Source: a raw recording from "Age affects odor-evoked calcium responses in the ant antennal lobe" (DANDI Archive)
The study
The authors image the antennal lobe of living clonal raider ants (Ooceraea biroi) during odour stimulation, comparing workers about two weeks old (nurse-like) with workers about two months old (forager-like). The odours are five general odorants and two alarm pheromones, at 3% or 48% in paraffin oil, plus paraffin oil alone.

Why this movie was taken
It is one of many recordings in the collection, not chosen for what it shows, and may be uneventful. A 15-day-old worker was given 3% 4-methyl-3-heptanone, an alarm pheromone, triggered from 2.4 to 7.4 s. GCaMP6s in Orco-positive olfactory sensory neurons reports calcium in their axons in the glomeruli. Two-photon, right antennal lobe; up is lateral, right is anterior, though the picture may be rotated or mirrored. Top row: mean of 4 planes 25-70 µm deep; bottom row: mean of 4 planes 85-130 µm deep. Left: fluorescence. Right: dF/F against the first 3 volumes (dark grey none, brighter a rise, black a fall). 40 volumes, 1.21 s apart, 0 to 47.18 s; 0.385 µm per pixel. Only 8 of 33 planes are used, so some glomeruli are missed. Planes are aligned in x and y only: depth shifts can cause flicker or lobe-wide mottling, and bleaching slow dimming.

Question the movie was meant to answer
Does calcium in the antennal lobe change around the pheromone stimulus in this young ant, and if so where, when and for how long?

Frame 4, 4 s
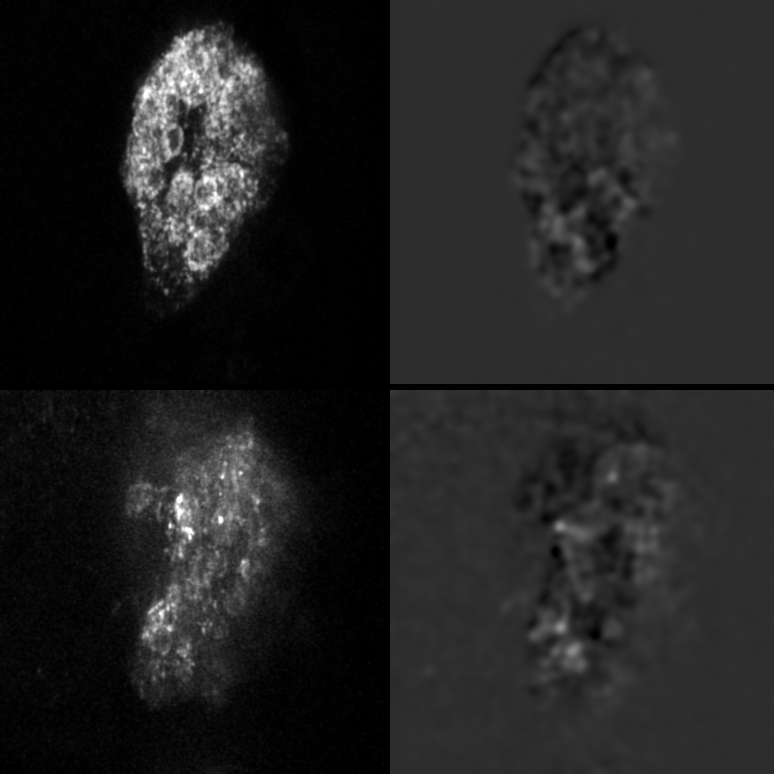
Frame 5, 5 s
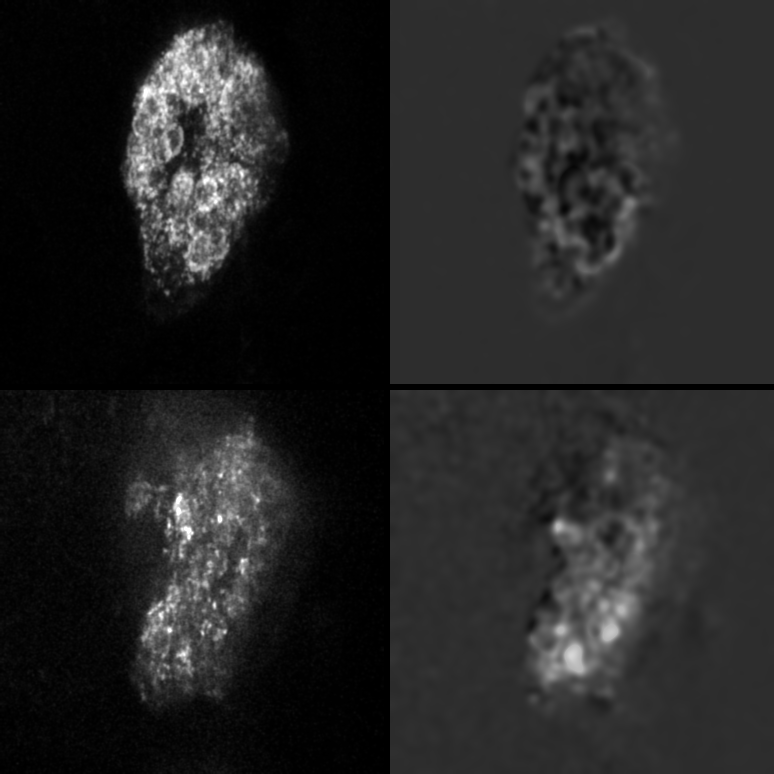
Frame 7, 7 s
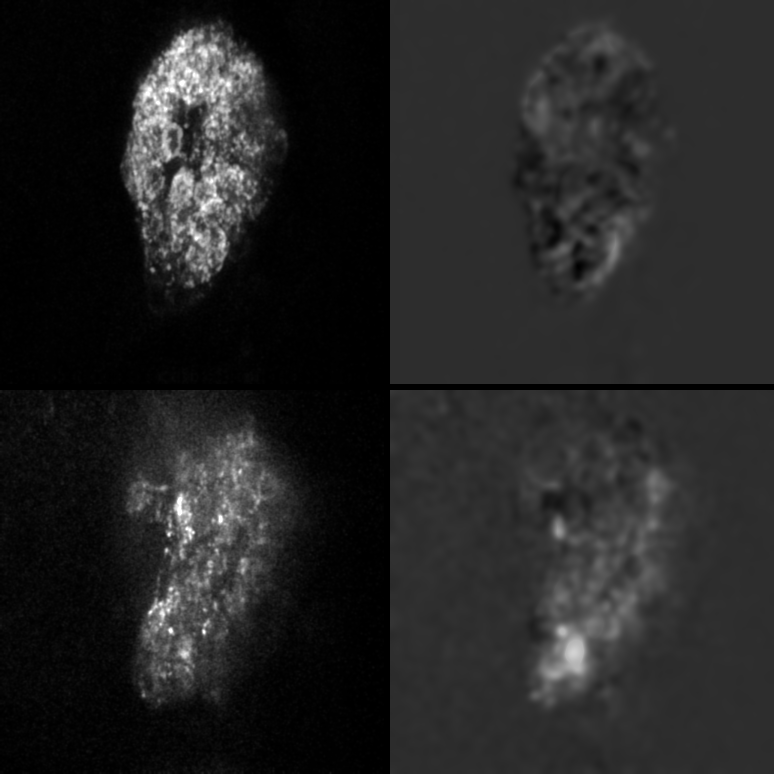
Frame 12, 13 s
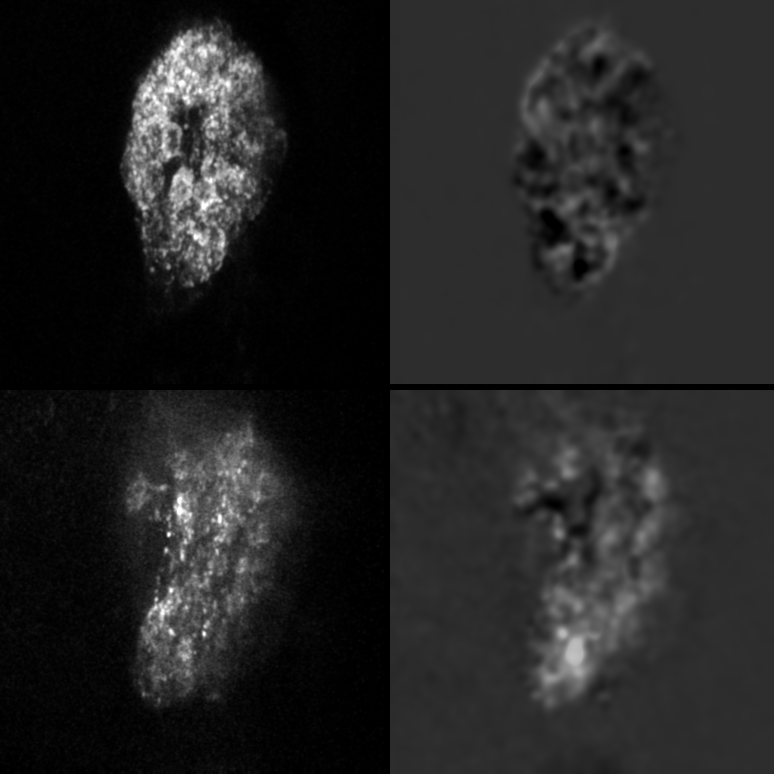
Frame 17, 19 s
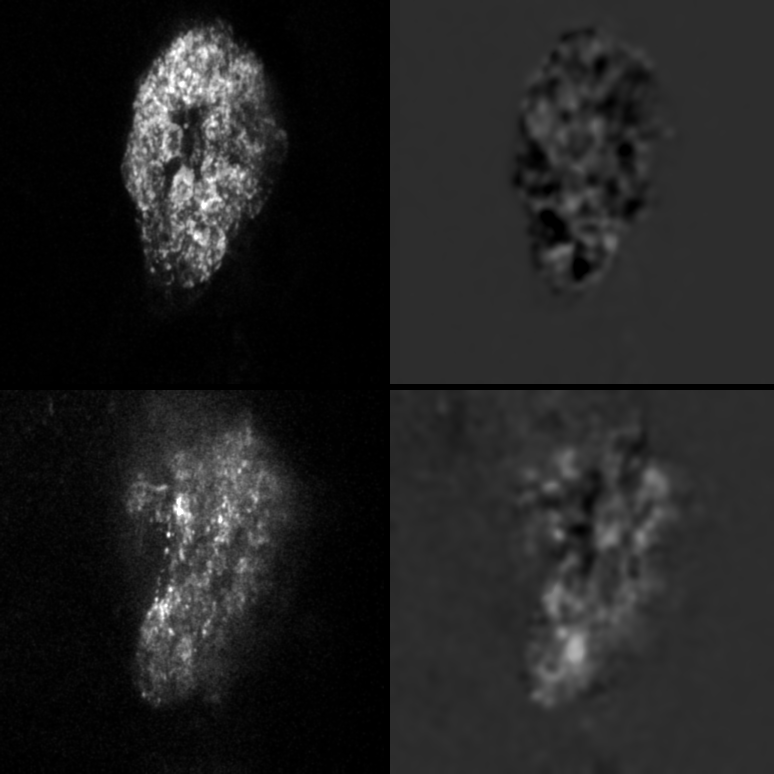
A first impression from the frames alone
Pheromone-linked calcium rise in one medial deep glomerulus outlasts the odour by more than 13 s and declines in stages. Frames: a candidate cluster appears at 4 s, becomes a compact patch by 5 s and holds its place. Earlier notes measured a peak near 2.8 times the pre-odour level at 6 s, 2.3 times at 8 s, about twice at 10-13 s and 1.6 times at 21 s, although the trigger ended at 7.4 s. At 25 s the deep structure resembles 21 s, but the patch no longer exceeds its surroundings. Knowledge: GCaMP6 calcium release is too fast to explain such a tail. Inference: a fast fall followed by a slow tail suggests continued weak firing from lingering pheromone, prolonged receptor activation or weak presynaptic inhibition. A long peripheral tail could help sustain alarm. The offset from the depth shift at about 10 s makes the size of the tail uncertain.

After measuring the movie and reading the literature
Ant scent signal outlasts the alarm odour
In two of two recordings from one young ant, a tiny spot in the smell centre of the brain brightened when an alarm scent was given and stayed bright for many seconds after the scent was switched off, but not in two other ants, and lingering scent or brain movement could explain part of it.

A worker ant receives a five-second puff of alarm pheromone, and calcium in a small cluster of sensory axon endings rises and stays raised. This was seen in 2 of 2 trials of one ant and not as a long tail in 2 other young ants given the same odour. The test most needed, depth correction of the main movie, cannot be run: none of its later frames returns to the starting depth.

The patch is about 5.6 um wide, rises at 4-5 s, peaks at 2.4 times baseline at 6 s and is about twice baseline from 8 to 15 s. After subtraction of the neighbouring ring it stays above late baseline to 21.8 s, 14 s after nominal offset. The ring itself brightens by up to half. Another spot scores as high in the same scan, and late drift alone can reach a ratio of 1.46, so this movie by itself is not conclusive.

The stages are not biology. The drop at 22-23 s and the rebound at 25 s appear at the same time in the ring, a distant disc and a second focus. Nor is the patch alone: two more foci occur, and three in the repeat trial.

The stronger evidence for the tail is the repeat trial. Its strongest sustained focus lies about 3.5 um from the expected place. The texture returns close to its starting state at about 15 s and 30-31 s; there the patch is still 1.79-1.59 and 1.49-1.39 times baseline while the lobe is slightly dimmer than at the start. No disc passes the same sustained threshold in the other four movies, including propionic acid in this ant and paraffin oil in an older ant.

What is seen is persistence in one animal; the cause is untested. The nearest paper I opened found that sustained moth pheromone responses had been largely due to odour adsorbed on tubing, though some remained with a cleaner device; fly sensory axons also show calcium outlasting clean odour pulses. A late, slow focus during propionic acid in the same ant argues against a pheromone-specific mechanism. Lingering odour is my leading inference. Weak presynaptic inhibition and a role in sustained alarm are untested.

The source paper takes its peak from frames 9-14, after nominal offset, integrates to frame 40, and its captions say time courses are plotted. It comments on slow decline only for 3-hexanone in one glomerulus. What remains new is only an ant example, in one animal, of a known kind of tail. Its interest is low unless odour at the antenna and depth are controlled.

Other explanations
1. Depth motion creates the tail. FOR: no z correction; texture drifts throughout the main movie; late drift alone reaches ratios of 1.46 there and 1.66 in the repeat trial; another main-movie spot scores as high as A. AGAINST: near-depth-matched frames in the repeat trial, recurrence at almost the same place, no disc above 1.3 in four other movies that also drift. About 15% for the whole tail; about 85% for the steps.
2. Lingering odour in line or antenna. FOR: vapour is carried from oil vials through valves and a manifold; PMC11449909 blames delivery tubing for earlier sustained pheromone responses; tails vary between ants and between trials. AGAINST: B falls much faster than A in the main movie; another ant has a brief response. About 60%.
3. Prolonged receptor activation or slow transduction. FOR: some sustained moth ORN activity survives a low-adsorption device. AGAINST: variation between ants and trials. About 20%.
4. A pheromone-specific tail. AGAINST: in the same ant given propionic acid, a focus at (246,121) appears from f8, late, and decays with tau about 47 s (2.04 in the scan). It is late-only and may be partly depth motion. Below 5%.
5. Weak GABAergic presynaptic inhibition: not testable here.

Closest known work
NEAREST: PMC11449909 (opened, passages): moth pheromone ORNs; earlier sustained responses attributed to odour adsorbed on delivery tubing, though some activity, up to >15 min, remains with a cleaner device and may be physiological. Same: sensory neurons outlasting a pheromone. Differs: moth, spikes, controlled pulses. Left as new: only an example in ant sensory axons, in one animal.
PMC11265976 (opened): source of these recordings; sparse alarm-pheromone responses measured well after odour offset; emphasises 48% and does not discuss this tail.
PMC5960692 (opened, passages): Drosophila ORN axon calcium includes prolonged responses outlasting a 10 s, nearly rectangular odour pulse. Differs: fly, general odorants.
PMC13733831 (opened, only a short text, no match for the searched words).
PMC10334690 (attempted from memory as the earlier raider-ant imaging paper; not in the open collection, unchecked).
PMC2841603 (search result only, not opened): Camponotus calcium imaging.

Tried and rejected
Staged decline: steps shared with distant tissue. Two-exponential decay: not preferred. Display saturation: about 0.05% of pixels per panel. Repeated frames: consecutive frames all differ. Bleaching: top lobe falls about 4% and cannot make a rise.
PROJECTION: each deep image is a mean of 4 planes 15 um apart, aligned only in x and y. A glomerulus shifting into a sampled plane can mimic a rise, and averaging dilutes or merges glomeruli. The 3-volume baseline includes depth jitter (correlation 0.94-0.98). Movies are 8-bit with gamma, which I inverted; the result was measured on fluorescence, not only on the dF/F panel.
AGAINST MY READING: late-drift nulls reach A's amplitude; (163,144) ties with A; ant 16035088 has a weak slow excess near 0.2 at a guessed site; ant 16041655 keeps 0.1-0.37 excess to the end, and its ROI was chosen from its own peak. In the oil movie onset ratios reach 1.49 at spots mostly near the image margin, but sustained scores do not exceed 1.14. Registration to ant 16041655 was unstable; oil and 16035088 sites were placed by eye, so the whole-lobe scan was added. Edge focus (157,312) keeps rising against its ring and is treated as drift.

